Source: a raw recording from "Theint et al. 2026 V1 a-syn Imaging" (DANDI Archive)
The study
Thy1-jRGECO1a mice were injected in primary visual cortex (V1) with alpha-synuclein pre-formed fibrils, which seed aggregates in neurons, or with a control solution, then imaged awake through a cranial window over the following months, as a model related to Lewy body dementia.

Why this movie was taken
It is one of many recordings of spontaneous and visually evoked activity, not chosen for what it shows, so it may be uneventful. Mouse 14, awake and head-fixed, faces a black screen 5 months after injection; the file does not say which injection it got. Two-photon imaging, upper layers of V1. jRGECO1a, a red calcium indicator, brightens in neurons and their processes when they fire; it does not report aggregates. Left: fluorescence, fixed contrast. Right: dF/F above each pixel's 30th percentile, 0% black to +60% white; faint flickering grain is photon noise. Pixels 1.1 µm. The 59.6 s excerpt has 150 frames, 0.4 s apart, each averaging 4 raw frames (10 Hz), so fast events are blurred. Frames are rigidly aligned and smoothed; motion in depth remains and bleaching is uncorrected. No stimulus times are given.

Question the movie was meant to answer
What spontaneous activity do V1 neurons and their processes show, where and when?

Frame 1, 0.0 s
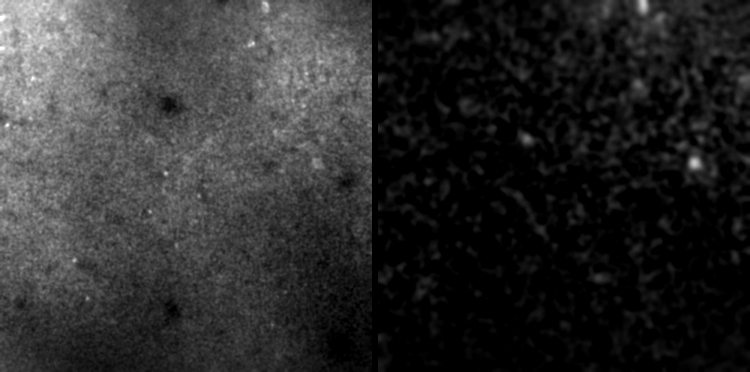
Excitatory cortical neurons in upper V1 are being filmed in an awake mouse facing a black screen. Most jRGECO1a signal at this depth comes from neuropil, the dense felt of dendrites and axons, with few clearly outlined cell bodies. The dark round gaps are probably blood vessels, which carry no indicator. Small steady points are probably indicator stored in lysosomes, known in these mice (PMC6181368). When a neuron spikes, voltage-gated channels admit calcium, which binds jRGECO1a and brightens the soma and processes. In Thy1-jRGECO1a mice the somatic signal halves in about 0.11 to 0.18 s (PMC6181368, under light anaesthesia), so one 0.4 s step can hold most of its decay. In awake mice, V1 stays active without patterned input, driven by recurrent and long-range input and by arousal. Alpha-synuclein seeds could alter this, but the injection is unknown and aggregates are invisible here.

At the start, the network is mostly quiet. One compact, roughly soma-sized spot stands well above its baseline and matches a faintly bright body in raw fluorescence, so it is probably a neuron; a weaker spot lies nearer the centre. Below that, a thin process about 80 µm long is faintly raised along its length, as expected of a dendrite carrying calcium. The bright streak at the field's edge could be activity or residual motion.

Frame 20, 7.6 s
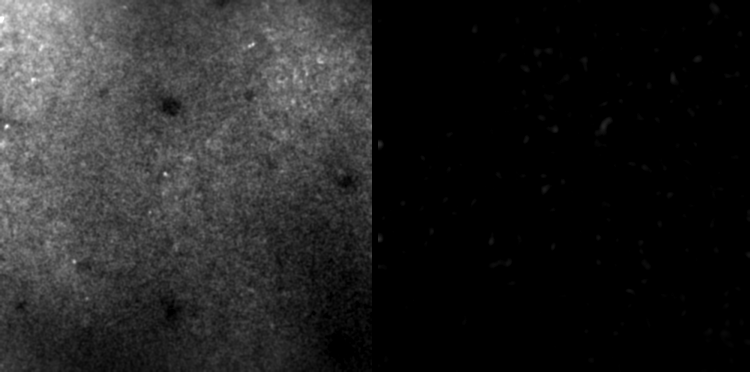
The network fired a brief, partly synchronous burst, gave further broad rises, and then fell silent. One neuron right of centre led at 0.8 s. At 1.2 s three well-separated cells brightened together, one near the brightest corner, one farther down that side and one close to the centre, each by about 30 to 50%. They were still raised at 1.6 s, so these are probably neurons firing a few spikes under shared drive. Neuropil rose with them, more on that side of the field than on the opposite side. By 2.4 s the burst had gone.

The strongest neuropil rise of this interval came later, at 3.2 s: it was field-wide, greatest in the upper region away from the brightest tissue, and only a few cells stood out. Another followed at 4.4 s, then a slow climb to 7.2 s, before the whole field dropped to baseline by 7.6 s. Neuropil sums many axons and dendrites, so these swings suggest shared input to different subgroups. Cell outlines and vessels kept the same fine pattern through each rise and fall, so large depth shifts are unlikely, though small ones cannot be excluded.

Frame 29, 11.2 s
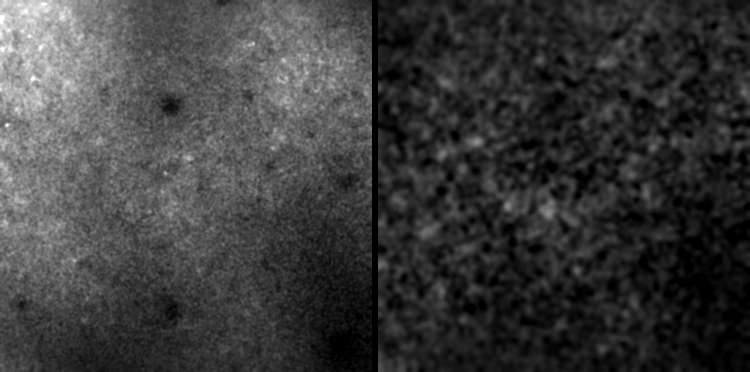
Individual neurons fired out of near-silence, and then neuropil rose in three pulses. At 8.4 s two neighbouring central cells, about 27 µm apart, brightened together, the larger by about 50%, while the neuropil around them stayed near baseline; both had faded by 8.8 s. This is probably a short burst shared by a local pair rather than by the whole network. A separate cell, near the lower edge away from the brightest tissue, was bright at 8.0 s, strongest at 8.8 s and faded by 9.6 s, so it probably fired more than once. Another cell appeared at 9.6 s, and as it faded by 10.4 s one brightened just above the upper vessel.

Neuropil was raised across most of the field at 9.2, 10.0 and 11.2 s and fell back between, almost to baseline at 10.8 s. Such breadth suggests shared input, perhaps tied to arousal or movement, which neither panel records. Ring-shaped cells stood out in the bright corner at 10.0 s, but the wider pattern of outlines and vessels did not change with the pulses, so large depth motion is not needed to explain them. The isolated cells remain the clearest evidence of firing.

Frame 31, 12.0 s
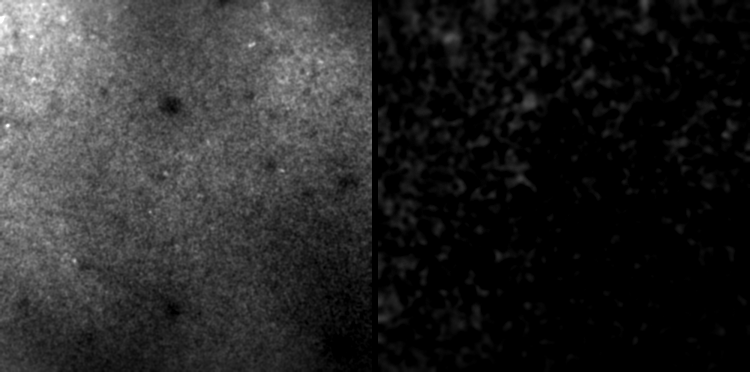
The broad wave ended within about 0.8 s, and the network returned to near quiet. Neuropil signal collapsed first on the side opposite the raw image's brightest tissue: by 11.6 s that half was already at baseline while the other stayed weakly raised. The central spots had gone too, and a pair of soma-sized spots had appeared in the still-active half, probably one or two neurons firing briefly, since they were lost by 12.0 s.

Shared input that ended earlier on one side would explain this. A drop within 0.4 s is compatible with jRGECO1a in Thy1 mice, whose somatic signal halves in under 0.2 s (PMC6181368), so speed alone does not point to motion. The fine pattern of cells and vessels also stayed the same in both halves of the field as the signal fell, which makes a large tilt or depth shift unlikely.

What remains is faint: a weak spot near the upper vessel and a small branched shape too close to noise to call a dendrite. The cell just above the vessel that brightened at 10.4 s is back at its baseline.

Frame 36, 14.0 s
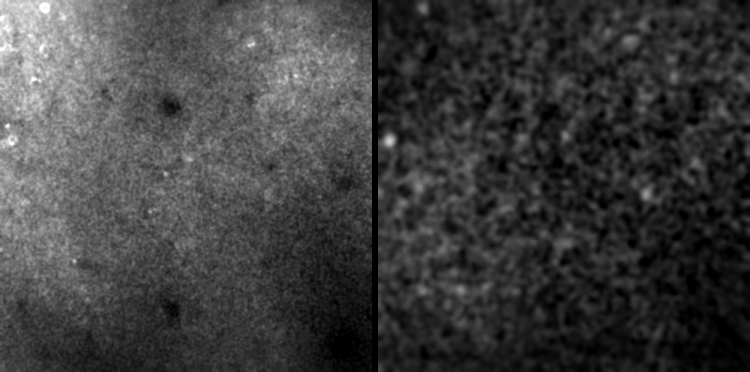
A few neurons fired first, then signal rose gradually across the neuropil. At 12.4 s three compact, roughly soma-sized spots stood out, mainly in the half that had fallen quiet first. All had faded by 12.8 s, so they were probably brief firing by separate cells rather than a sustained group event.

Neuropil then brightened at 13.2 s low on the side of the raw image's brightest tissue, strengthened there at 13.6 s and covered nearly the whole field by 14.0 s, still weakest in the lower part of the opposite side. Shared input recruiting axons and dendrites over about 1 s fits this well. Some rings and discs became clearer in the bright corner and others fainter, as expected if different cells were active, but the overall pattern of outlines, vessels and steady points changed no more than between quiet frames. Large depth motion is therefore an unlikely cause, although a small shift could contribute.

The brightest spot at 14.0 s coincides with a newly visible ring at the field's edge, cytoplasmic indicator around a dark nucleus. This is a neuron and probably fired, since it rose about 40% above its surroundings in one step.

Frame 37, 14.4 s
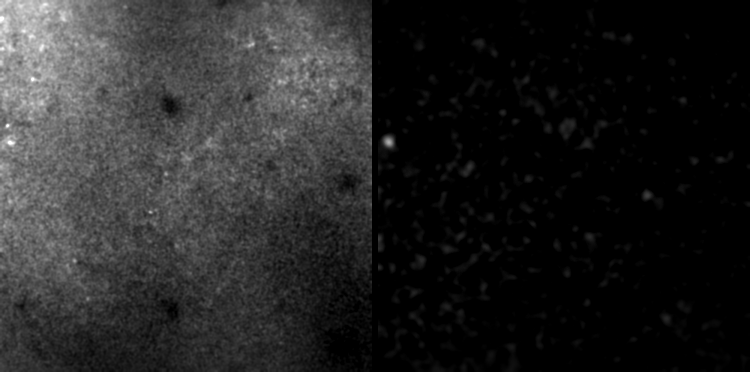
The neuropil signal collapsed across nearly the whole field within one 0.4 s step, from about 9% to near zero, leaving one cell clearly above baseline. Input to many axons and dendrites probably stopped almost together. In Thy1-jRGECO1a mice the somatic signal halves in under 0.2 s (PMC6181368), so a large fall within one step is possible without tissue motion, although a complete loss implies a sharp stop. Some rings in the bright corner dimmed with the neuropil, but the steady points and the overall pattern of outlines and vessels stayed in focus, so a large shift in depth is unlikely.

The neuron at the field's edge stayed bright, about 40% above its surroundings, while the neuropil fell. Given the fast indicator, this probably means that it kept firing into this step rather than that calcium from an earlier burst lingered. A second, much weaker spot right of centre also outlasted the collapse, perhaps another recently active cell.

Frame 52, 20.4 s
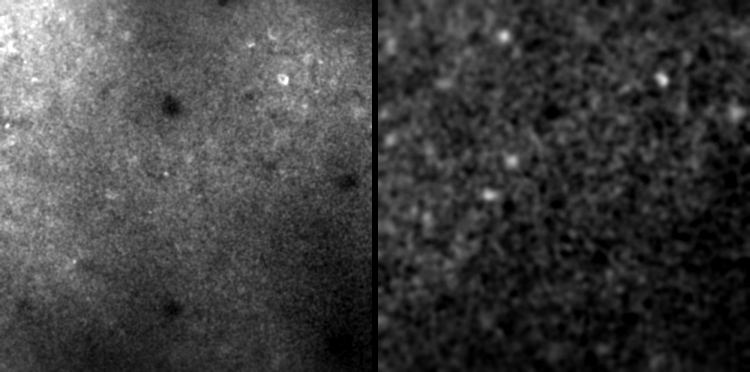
The network alternated between silence and four separate broad rises, and one neuron fired in short episodes around them. After near-silence at 14.8 to 15.2 s, when the edge neuron had also gone, neuropil rose across the field at 15.6 s and fell within 0.4 s. At 16.4 s a ring-shaped neuron on the far upper side brightened by about 40% in a nearly quiet field, with a second spot far below it. Neuropil rose again at 17.6 s, mostly in that upper region, and the ring was then close to its resting level, so it did not simply follow the neuropil.

After silence at 18.4 s, signal rose strongly at 18.8 and 19.2 s but almost only on the side of the brightest tissue, and it was gone by 19.6 s. The ring fired at 20.0 s, ahead of a field-wide rise at 20.4 s, when several other compact cells also stood out. The side-restricted pulse suggests input that reached only part of the field, and the pattern of outlines did not tilt with it. The ring's outline was present between its episodes, which favours at least two short bouts of firing.

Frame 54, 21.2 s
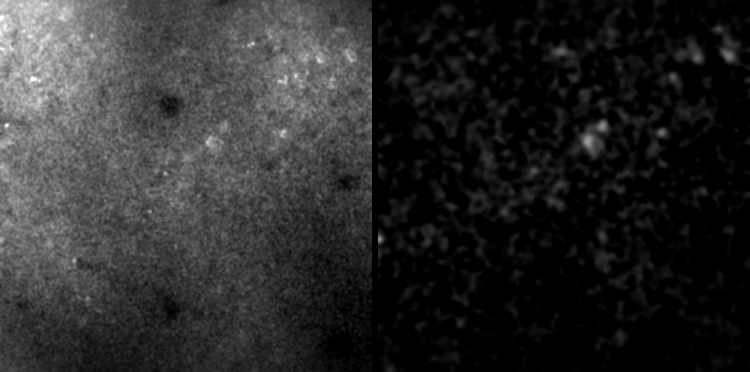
The broad active period ended within about 0.8 s, and different neurons stood out at each step. At 20.8 s signal had fallen on the side opposite the raw image's brightest tissue but stayed raised near that tissue, the same order as at 11.6 s, so input may again have stopped earlier on one side. The bright ring-shaped neuron lost most of its signal within 0.4 s while its outline was still visible. That is the expected speed for jRGECO1a in these mice, so it supports a short burst rather than a change of focus. A cell near the far upper corner was bright at 20.8 s and weaker at 21.2 s.

By 21.2 s, two adjacent central cells had each brightened by about a third against quiet neuropil. They sit where the neighbouring pair fired together at 8.4 s, so the same two neurons probably share local input or connect to each other. The wider pattern of outlines was no closer to that of 8.4 s than expected by chance, so a return to the same depth does not readily explain their joint reappearance. A third cell, farther toward the opposite edge, was active too.

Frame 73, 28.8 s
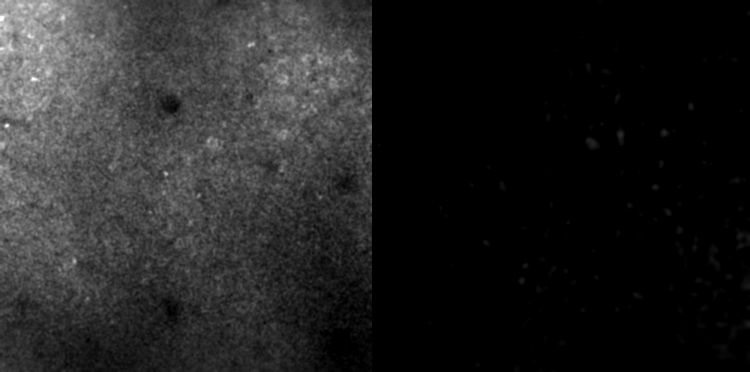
Individual neurons and small groups fired in turn while the neuropil rose and fell weakly, and by 28.8 s the network was almost silent. The ring-shaped neuron in the far upper region brightened at 22.4 s and faded by 23.2 s. A cell between that region and the upper vessel was bright at 23.6, 24.8 and 26.0 s and dimmer between, so it fired repeatedly rather than clearing calcium slowly.

At 24.4 s three cells brightened together, near the bright corner, farther down that side and near the centre, about 150 to 230 µm apart. These are the same positions that led the 1.2 to 1.6 s burst, so part of this network seems to act as a recurring group; such ensembles are known in spontaneous V1 activity (PMC8376248). The last two stayed raised at 24.8 s. Two cells near the upper edge flashed at 26.4 and 26.8 s.

At 28.4 s the adjacent central pair seen at 8.4 and 21.2 s fired again in a near-silent field and then faded by 28.8 s. Its third joint appearance strengthens the case for coupled neurons, while neuropil was only modestly raised, most at 24.4 and 26.8 s.

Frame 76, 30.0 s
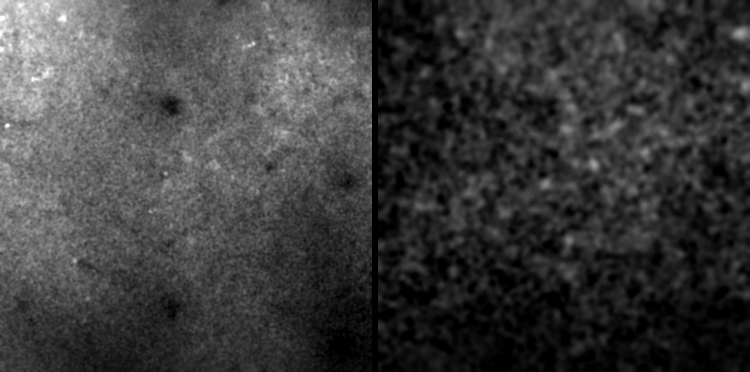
V1 left its near-silence and entered another field-wide rise, building over about 1.2 s. At 29.2 s weak neuropil patches appeared mainly in the centre and on the side opposite the raw image's brightest tissue. They covered most of the field by 29.6 s and strengthened by 30.0 s, most in the upper region away from the brightest tissue and least along the lower edge. Several earlier rises were strongest beside the brightest tissue, so the broad input does not follow one fixed route.

Two neighbouring cells in the upper corner region led at 29.2 s. One, a bright disc in raw fluorescence, lost most of its dF/F peak by 29.6 s, so it probably fired briefly; the other was weaker but still visible.

By 30.0 s different, faint central spots stood out. Some cell rings looked less distinct as the neuropil around them brightened, which is expected when haze rises around them. The steady points kept their focus through the rise, so shared input, perhaps from arousal, explains it better than a shift in depth.

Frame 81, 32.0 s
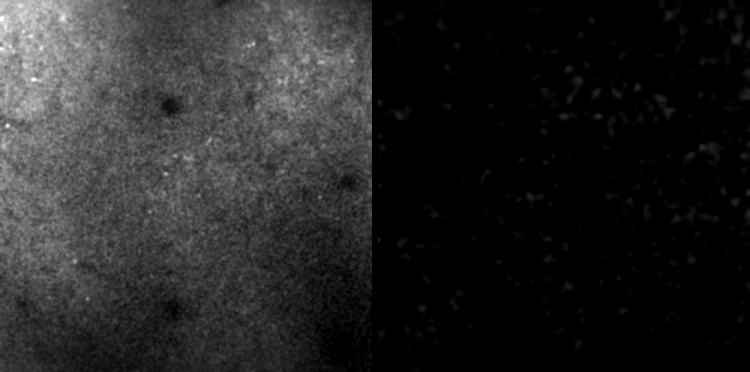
Neuropil activity fell in steps while individual neurons fired in turn, and the network is now almost silent. At 30.4 s a ring-shaped neuron in the upper corner region opposite the brightest tissue stood out strongly. By 30.8 s its dF/F peak had gone but a dim outline remained, which favours brief firing over focus alone. A cell below it then became the brightest element, about 50% above its surroundings, with another just below the upper vessel, as neuropil rose a second time.

Also at 30.8 s, a beaded streak about 50 µm long lit up in the lower part of the field beneath the brightest tissue, with a patch of raised neuropil above it. It is probably an active dendrite, although a row of separate spots is possible. Only its lower end was still raised at 31.2 s, so calcium had cleared from most of it within 0.4 s.

Weak neuropil signal was still widespread at 31.6 s, then vanished almost everywhere by 32.0 s. Cells, vessels and steady points kept their pattern through this drop, so an abrupt end of shared input is a better explanation than tissue movement.

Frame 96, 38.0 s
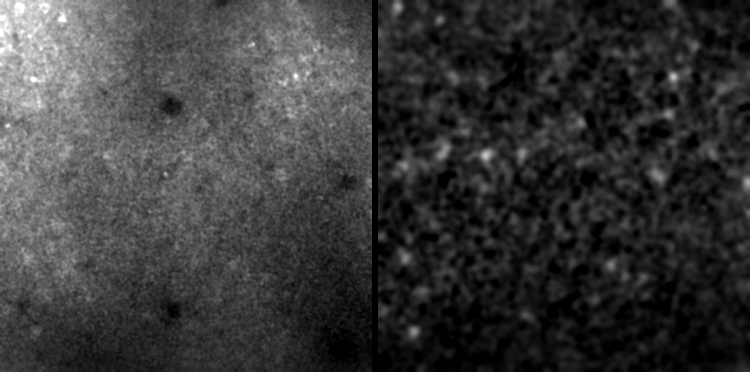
V1 first reached its deepest quiet so far, at 32.4 s, gave one field-wide pulse at 33.2 s that was gone by 33.6 s, and then climbed into lasting activity. Neuropil was raised across the field by 35.2 s and stayed raised, with smaller dips. At 35.2 s the three cells that fired together at 1.2 and 24.4 s were raised again, more weakly, which supports a recurring group.

At 36.0 and 36.4 s the imaged plane itself shifted: steady points blurred and many cell outlines changed together, more than at any earlier step. Neuropil hardly changed at that moment, so even a clear depth shift need not mimic a broad rise. The outlines did not return to their earlier pattern by 38.0 s.

Several cells then stood out. Two neighbours below the bright corner led at 36.8 s; one dimmed while the other stayed bright to 38.0 s, and a cell farther down held its signal throughout. Another, between centre and far upper corner, flashed at 37.6 s, as it had at 30.8 s. These cells may be firing under shared drive, but some newly entered the plane, so raised fluorescence alone is weaker evidence from here on.

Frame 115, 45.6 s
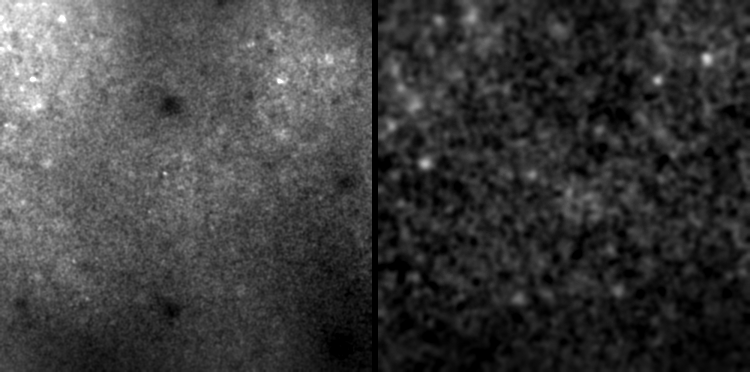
V1 stayed active throughout this interval, with repeated broad rises and no return to silence. Neuropil peaked at 38.8, 39.6, 40.4, 41.6 and 45.2 s, with troughs between; even its lowest level, at 44.8 s, was above the earlier quiet periods. The plane had recently shifted, so part of this raised level may be a changed baseline.

At 38.8 s many cells stood out at once, including a ring in the far upper corner and a central cell. The central cell stayed bright through 39.6 s and returned at 41.6 s. As neuropil rose at 40.4 s, a cell near the opposite edge dominated, then faded within 0.8 s, so it probably fired a short burst. Two spots left of centre were raised at 40.4 s, dimmed, and were bright again at 41.6 to 42.0 s.

The neuron near the bright corner, a leader of the first burst, stayed raised from 41.6 to 43.2 s and was brightest at 42.8 s. jRGECO1a clears far faster than that, so it probably fired repeatedly, this time without its two former partners. At 45.2 s the cell that flashed at 30.8 and 37.6 s flashed again. At 45.6 s one of the 39.2 s pair below the bright corner was active without its partner.

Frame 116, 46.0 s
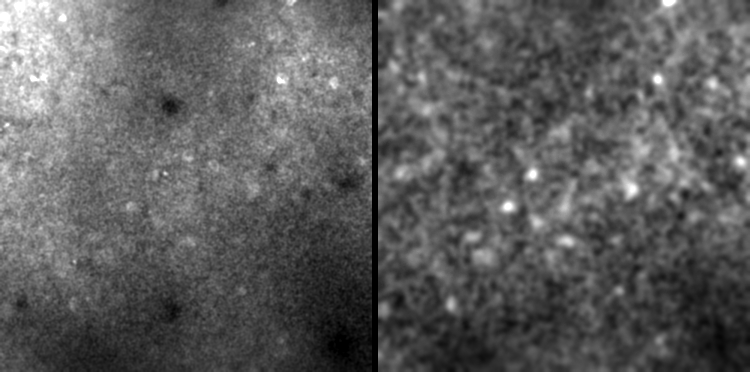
V1 moved from moderate activity to its strongest field-wide rise so far within 0.4 s, with mean neuropil signal going from about 8% to 20%. It rose in every part of the field, least along the lower edge, and several neurons stood out together, including cells left of and below the centre. Such a sudden, broad increase suggests a shared input reaching many axons and dendrites, perhaps linked to arousal or movement. jRGECO1a can brighten this fast. Cell outlines and vessels changed no more than between ordinary neighbouring frames at this step, so a large depth shift is not evident, although a smaller one could add to the signal.

The ring-shaped neuron in the far upper corner stayed in place and bright, and a weak spot just left of centre became strong; both are plausible cases of firing. The other upper-corner cell disappeared while a separate disc appeared nearby. With an indicator that clears in well under 0.4 s, one cell falling silent as another fires would look the same as a small change of focus. The cell below the bright corner also dimmed, consistent with a short burst just before.

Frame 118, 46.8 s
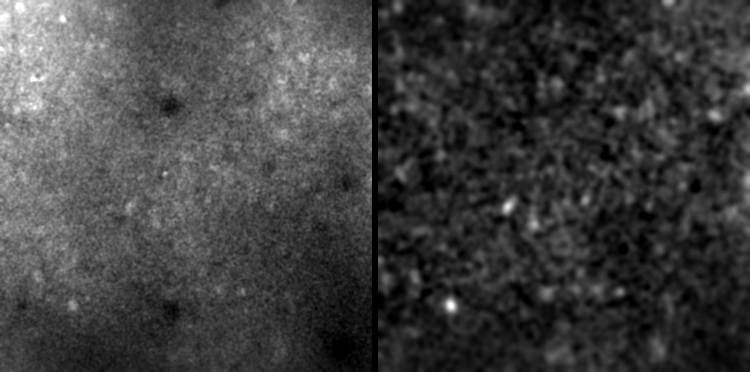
The field-wide rise is decaying over about a second rather than ending at once: mean neuropil signal fell from 20% to about 15% at 46.4 s and was still near 10% at 46.8 s, as high as many earlier peaks. This is much slower than jRGECO1a clearance in Thy1 mice, so the shared input probably declined gradually.

The imaged tissue moved as this happened. Steady points near the upper corner blurred at 46.4 and 46.8 s and cell outlines there softened, so some cells may have entered or left focus.

The neuron between the two lower vessels rose at 46.0 s, became one of the brightest at 46.4 s and stayed bright at 46.8 s as neuropil fell. A cell left of centre peaked at 46.4 s as a distinct ring and dimmed without vanishing. Both probably fired for longer than one step, because calcium signal from a single short burst should have largely cleared. A cell on the far side flashed strongly at 46.4 s and left a weaker trace; it lies where a cell dominated at 40.4 s, so this is probably the same neuron firing again, although the focus change leaves some doubt.

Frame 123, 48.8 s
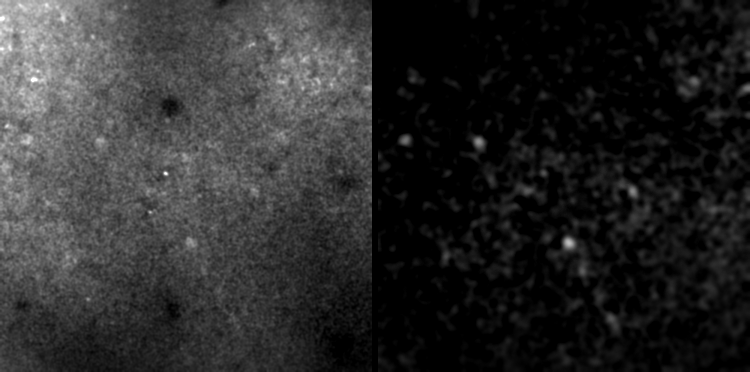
Single neurons fired one after another, some for more than a second, while the neuropil sank to a low level. The cell left of centre, already active at 46.0 s, peaked again at 47.6 s as a clear disc and then faded through 48.4 s. The cell right of centre was bright at 47.2 s, dimmer at 47.6 s, strongest at 48.4 s and weak by 48.8 s. With an indicator that clears in well under 0.4 s, both sequences suggest renewed firing rather than slow decay, and the last drop needs no change of focus. A third neuron, between the brightest tissue and the upper vessel, held its signal from 47.2 to 48.0 s and had faded by 48.8 s. The neuron between the lower vessels had mostly gone by 47.2 s.

Weak neuropil signal lay beside the brightest tissue at 47.6 s but on the opposite side by 48.4 s, which suggests input shifting between regions.

At 48.8 s a cell below centre leads, with a thin process about 90 µm long running away from it toward the lower edge, faintly raised along its length. This is probably one of its dendrites sharing its calcium signal. A different cell left of centre is also bright.

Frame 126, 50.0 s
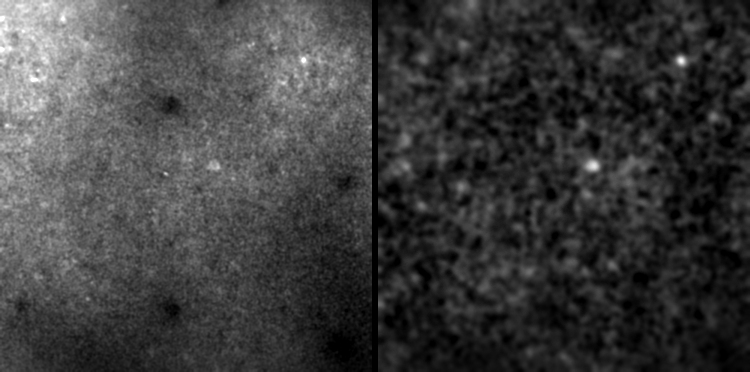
V1 moved from low activity into a field-wide rise, with different neurons standing out along the way. The cell leading below centre at 48.8 s had lost most of its signal by 49.2 s, as expected after a short burst with this fast indicator. A neuron left of centre, roughly midway between the brightest tissue and the centre, was bright at 48.8 and 49.2 s, weaker at 49.6 s and nearly gone by 50.0 s, so it probably fired for about a second. Nearer the upper vessel, the neuron that was active until 48.0 s had dimmed by 48.8 s and rose again briefly at 49.2 s; the two are separate cells.

In the far upper corner, a compact spot, probably a cell, appeared at 49.6 s, before most of the neuropil rise, and held its place at 50.0 s, so local firing is plausible.

By 50.0 s neuropil was raised almost everywhere and a central neuron had emerged as a small ring, about 40% above its surroundings. Shared input could explain both. The steady points were slightly softer than in earlier, quieter frames, so depth movement may add a little to the signal.

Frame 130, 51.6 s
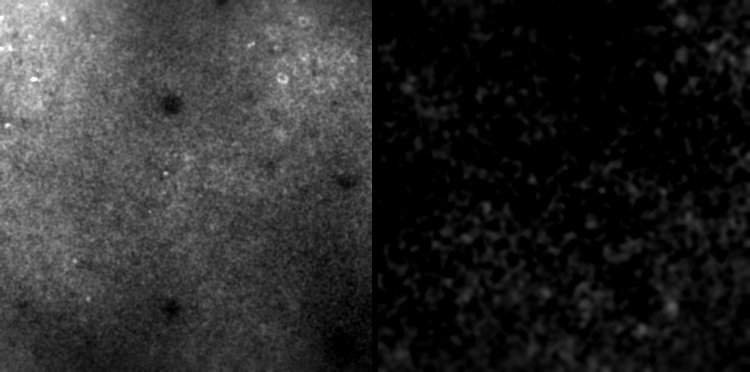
V1 reached the peak of this rise at 50.4 s, then sank to low activity by 51.6 s. At the peak three compact cells stood out: one near the upper vessel, one toward the edge opposite the brightest tissue, and one near the upper edge. The first two were weaker but still present at 50.8 s. The second lies where a cell flashed at 40.4 and 46.4 s, so one neuron probably joined three separate broad rises. The central cell leading at 50.0 s dimmed within 0.4 s, which fits a short burst reported by a fast indicator.

Neuropil signal fell over about 1.2 s, slower than several earlier collapses and much slower than jRGECO1a clearance, so shared input probably declined gradually. By 51.2 s it had faded most on the side opposite the brightest tissue, and by 51.6 s weak signal remained mainly in the lower half. Steady points became somewhat sharper as the signal fell, so a small depth change may contribute.

At 51.6 s two neurons in the far upper corner region show clear cytoplasmic rings yet little dF/F. They are probably near rest; a visible ring alone is not evidence of firing.

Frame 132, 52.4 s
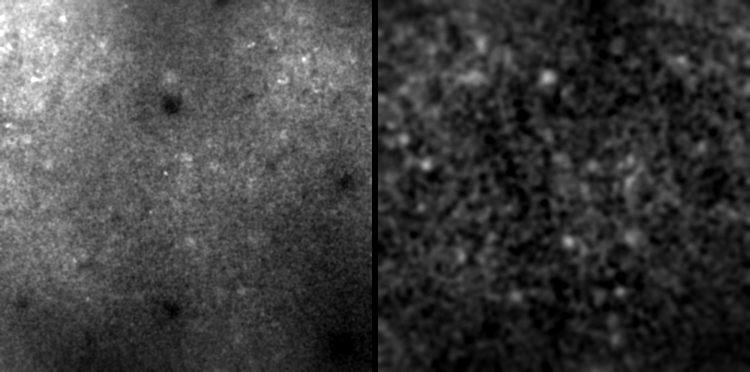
V1 left low activity for another field-wide rise, with a different set of cells standing out at each step. At 52.0 s, neuropil was modestly raised almost everywhere, and a compact element in the far upper corner led, probably a small cell or a slice of one. It lies where a spot was bright at 49.6 and 50.0 s, so the same neuron probably fired again. By 52.4 s its signal had halved, as expected after a short burst with an indicator that clears in under 0.4 s.

The neuron just above the upper vessel emerged at 52.0 s and strengthened by 52.4 s as a faint raw disc, while the vessel beside it stayed compact. It matches the position of the cell that brightened there at 10.4 s, so it is probably the same neuron returning. Other spots appeared at 52.4 s near the brightest tissue and below centre, where a cell had led at 48.8 s.

Shared input could recruit these scattered cells. Some upper-corner outlines changed too, but the overall pattern of cells and vessels changed no more than usual, so any depth shift was small or local.

